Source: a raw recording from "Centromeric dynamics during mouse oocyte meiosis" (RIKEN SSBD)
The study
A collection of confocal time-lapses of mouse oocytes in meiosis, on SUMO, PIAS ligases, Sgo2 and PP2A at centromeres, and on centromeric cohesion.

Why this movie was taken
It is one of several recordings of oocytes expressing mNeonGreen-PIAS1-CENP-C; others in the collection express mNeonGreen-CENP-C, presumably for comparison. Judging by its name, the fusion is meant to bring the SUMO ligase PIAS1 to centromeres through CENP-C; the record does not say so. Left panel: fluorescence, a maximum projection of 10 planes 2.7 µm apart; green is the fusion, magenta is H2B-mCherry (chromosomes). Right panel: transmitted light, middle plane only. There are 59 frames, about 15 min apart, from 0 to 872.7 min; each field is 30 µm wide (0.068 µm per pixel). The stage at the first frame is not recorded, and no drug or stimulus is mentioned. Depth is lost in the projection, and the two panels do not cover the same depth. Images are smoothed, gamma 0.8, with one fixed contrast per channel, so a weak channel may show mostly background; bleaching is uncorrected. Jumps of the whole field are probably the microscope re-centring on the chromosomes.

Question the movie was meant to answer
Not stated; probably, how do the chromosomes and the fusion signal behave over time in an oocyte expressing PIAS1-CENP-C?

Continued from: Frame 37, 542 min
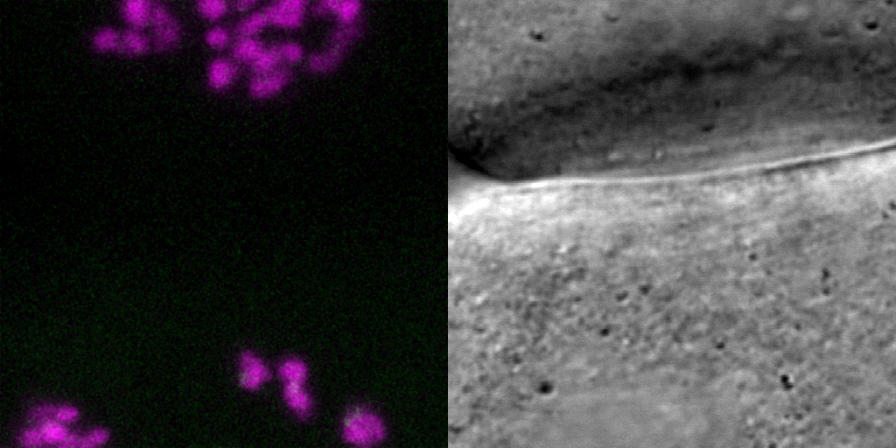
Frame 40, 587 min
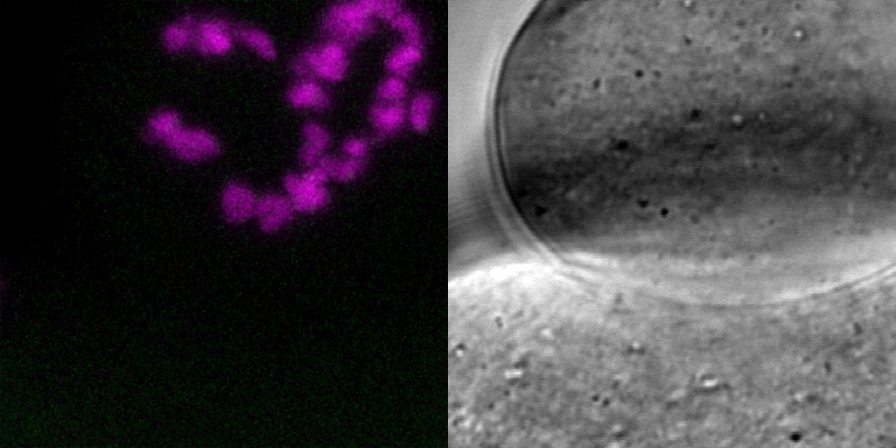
The two meiosis I products remain separate cells with condensed chromosomes and no sign of nuclei reforming. In the presumed polar body, the set opens further into an arc of single and paired lobes, about 20 by 16 µm and running to the field edge by 587 min. Residual or newly assembled microtubules could spread the chromosomes this way, but paired lobes alone cannot distinguish dyads from adjacent single chromatids.

The oocyte's chromosomes keep fusion foci at 557 min and, faintly, at 572 min, then almost all leave the view, so meiosis II progress cannot be followed. Polar-body chromosomes in the same frames show almost no fusion despite strong H2B. Uniform bleaching is therefore unlikely to explain the difference; loss or poor replenishment is more likely, although depth still matters.

The presumed polar body is at least 27 µm wide, which is large for mouse. Incomplete spindle migration could cause this, but flattening could contribute. The more gently curved lower cell remains the likelier oocyte.

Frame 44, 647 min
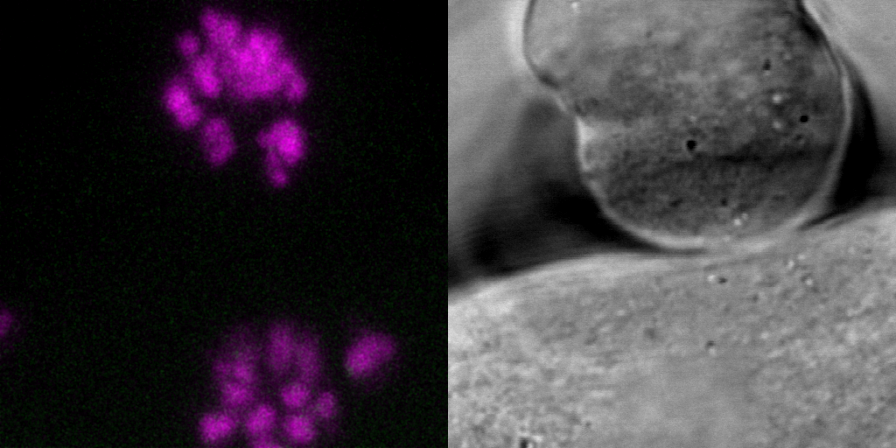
The polar body rounds up and draws its chromosomes together, while the oocyte stays in meiosis II with a partly gathered set. By 602 min both sides of the upper cell are visible, about 25 µm apart, which strengthens its identification as a large polar body. From 632 min its contact with the oocyte narrows, and by 647 min one side is indented. Cortical contraction could do this, perhaps before division or degeneration, but rotation or a focus change could too. Its chromosome arc closes to about 10 by 12 µm, with some bodies merging in projection.

The oocyte's main group re-enters view from 617 min and by 647 min lies over a granule-poor zone, probably a meiosis II spindle. A two-lobed body and another at the field edge remain outside it, so alignment looks incomplete; dyads and chromatids still cannot be distinguished.

Fusion is now barely detectable on the oocyte's chromosomes too: its foci are still brighter than the polar body's at 617 min and nearly level with them by 647 min. The oocyte therefore also loses signal, roughly 2 h or more after the polar body did. Bleaching and true loss could both contribute to this later fading, but shared exposure cannot explain why the polar body's signal went first.

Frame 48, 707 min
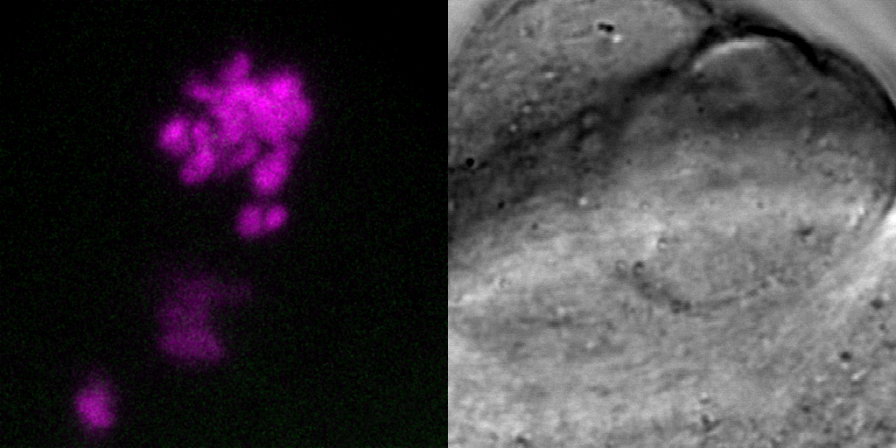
The two cells have turned relative to each other and to the focal plane, while neither chromosome set is seen to divide. The polar body's side indentation shallows to a kink by 662 min, but a notch shows again on the same flank at 692 min and an oblique boundary crosses the upper part by 707 min, so the cell surface stays lobed or folded. From 677 min the polar body's lower edge overlaps the oocyte instead of meeting it at a clean contact. With H2B still in one mass, these outlines are poor evidence of division.

The polar-body chromosomes stay condensed and crowded. Two lobes stretch about 3 µm apart toward the oocyte at 662 min, then lie side by side by 707 min, through residual movement or rotation.

The oocyte's main group dims at 692 min and appears narrower by 707 min, with a body still apart from it. Depth probably explains the dimming, so neither plate formation nor chromosome loss can be inferred. Nothing in view shows anaphase II, consistent with the usual metaphase II arrest. Fusion remains near background on both sets.

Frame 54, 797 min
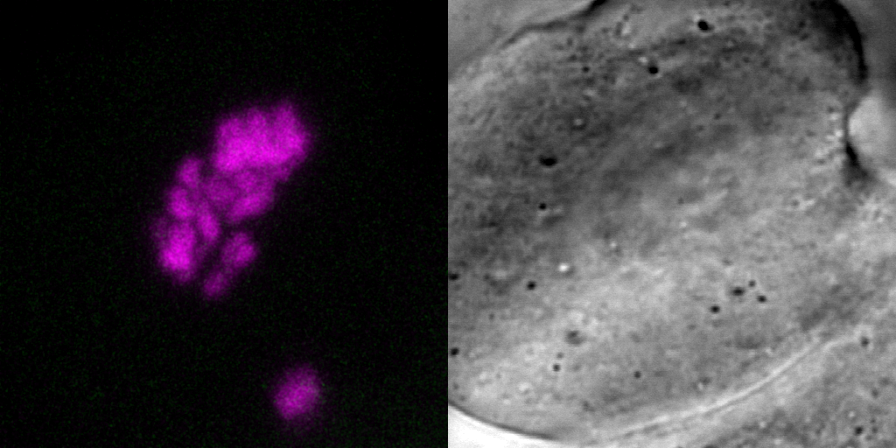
The upper cell keeps turning relative to its neighbour, while its chromosomes stay condensed in one connected set with no visible anaphase. Between 722 and 797 min the set tilts and changes from about 10 by 12 µm to 7 by 15 µm, probably because a broad array is now seen closer to edge-on. A compact cap is distinguishable from looser lobes by 737 min, but no clear gap opens between them. The two outlying lobes spread apart, then lie together alongside the set.

The cell outline is indented on both sides of an upper lobe by 767 min, and one notch remains at 797 min. Cortical constriction could produce this, but without H2B segregation it may only be a deformed or overlapping surface. Since this cell spans at least 30 µm, I should call it the polar body less confidently.

The other cell's main group disappears by 737 min, probably by leaving the imaged depth. Its presumed outlying body remains, now overlying the cell contact, so its alignment and ownership are uncertain. The fusion stays near background.

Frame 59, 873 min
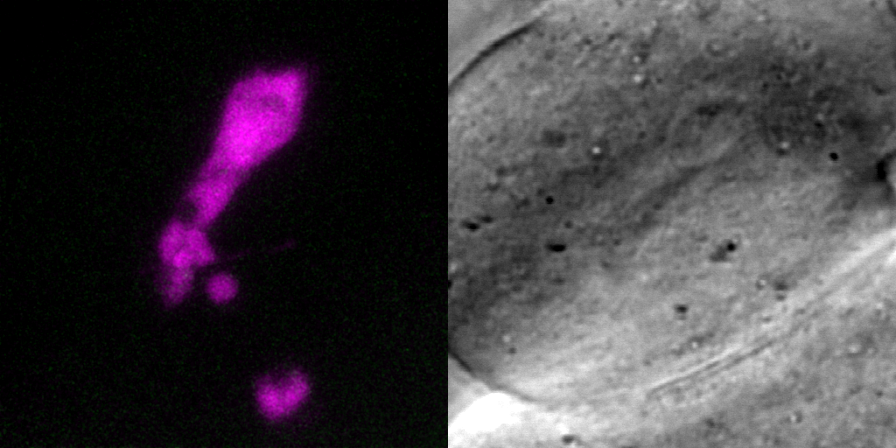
The upper cell's chromosomes lose their separate outlines and are drawn into one stretched, linked mass, without dividing into two clean sets. Merging begins in the cap, which is smooth and tapered by 828 min. By 843 min it ends in a small knob, and the whole set has lengthened from about 15 to 19 µm. At 873 min the cap is paddle-shaped with a dimmer patch, a chromatin bridge joins it to the lower lobes, and a fine H2B thread extends from them.

Rotation cannot create such threads, so something is probably pulling on tangled or sticky chromatin. Degeneration, an abnormal anaphase with bridges, or irregular nuclear reformation could each do this. H2B becomes more compact and brighter, arguing against extensive decondensation, but no envelope or spindle marker can decide. The cell's flank is deeply notched at 828 min and a gap opens beside it at 858 min, but neither furrow is seen to cross between the two ends of the chromatin, so its surface is lobed without a completed division.

The outlying body becomes two-lobed and now lies beyond the cell contact, favouring the lower cell. That cell's main set stays out of view, so its meiosis II outcome is unknown. With fusion still near background, centromeric behaviour here cannot be assessed or tied to PIAS1.

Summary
The oocyte begins with its germinal vesicle intact, its decondensed chromatin carrying large fusion foci, probably clustered centromeres (0 min). The nucleolus disassembles and soluble fusion disappears by 15 min, indicating envelope breakdown, presumably driven by CDK1. Chromatin condenses by 30–45 min and individual bivalents appear by 75–90 min. From about 135 min many bivalents lie around a central space with centromeres inward and arms outward, as in the prometaphase belt of mouse oocytes (PMC12457643), where unlabelled spindle microtubules probably hold kinetochores and push arms aside. About 20 bivalents stay intact to 391 min in a rounded array, probably a belt or plate seen end-on. Homologues begin separating between 391 and 406 min, presumably through separase, and form two sets with centromeres leading at 421 min. Cytokinesis is complete by 466 min without nuclear reformation, and the probable polar body's chromosomes lose most of their fusion by then, well before the oocyte's. The lower cell's chromosomes scatter by 497 min and only partly regroup by 647 min before leaving view. The upper cell's set closes up, then stretches into one linked mass (828–873 min).

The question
The movie answers this partly. Chromosomes condense, individualise, form a belt-like array and enter anaphase I about 6.3–6.8 h after envelope breakdown, slightly before the 7–9 h reported for mouse oocytes (PMC6168559), so the fusion neither blocked nor delayed meiosis I here (15, 75–166, 286–391, 406–466 min). Two CENP-C-only oocytes in the same collection took about 6 and 10 h, so one oocyte's timing says little. Fusion concentrates at probable centromeres, initially also along chromatin, then mainly as foci through anaphase I; the CENP-C-only oocytes show the same early chromatin signal, so it probably comes from the CENP-C part. Fusion falls to about a third of the oocyte's level in the polar-body set by 466 min, and nears background there by 512 min and in the lower cell by about 647 min. Bleaching may contribute to the later fading but cannot explain the difference between the two sets. Segregation accuracy and meiosis II outcome remain unknown. With no SUMO readout and no matched ligase-dead fusion, nothing can be attributed to PIAS1 activity.

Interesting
1. The polar-body set lost fusion around cytokinesis while the oocyte's set, equally bright in H2B, kept it (421–466 min). In two CENP-C-only oocytes the two sets stayed similarly marked or the polar body's kept more, and foci remained visible to the end. Confidence: moderate for the difference, low for any link to PIAS1. Test: several oocytes per construct with full-depth stacks and a bleaching control, including ligase-dead PIAS1-CENP-C.

2. The division produced an upper cell at least 25–30 µm wide, large for a first polar body. Incomplete spindle migration could explain this; flattening could exaggerate it, and which cell is the oocyte is not certain. One CENP-C-only oocyte also made a large second cell, so PIAS1 is not needed for it. Confidence: moderate. Test: whole-cell volumes with labelled spindle and cortex.

3. Lower-cell chromosomes scattered over about 21 µm after meiosis I (497–542 min), and some bodies remained outside the main group at 647 min. A CENP-C-only oocyte also scattered its chromosomes, over about 15 µm, but regathered them about 3 h after anaphase, so scattering alone is ordinary prometaphase II; the incomplete regrouping could reflect single chromatids from weakened centromeric cohesion. Confidence: high for scattering, low for cohesion loss. Test: chromosome spreads counting kinetochores per body, with Rec8 and Sgo2 staining.

4. The upper cell's chromatin merged and stretched, with a bridge and a fine thread (828–873 min). Pulling on tangled or sticky chromatin is likely; abnormal anaphase, degeneration or irregular nuclear reformation are possible causes. Confidence: high for the stretching, low for cause. Test: longer imaging with tubulin, lamin and viability markers, plus nocodazole.

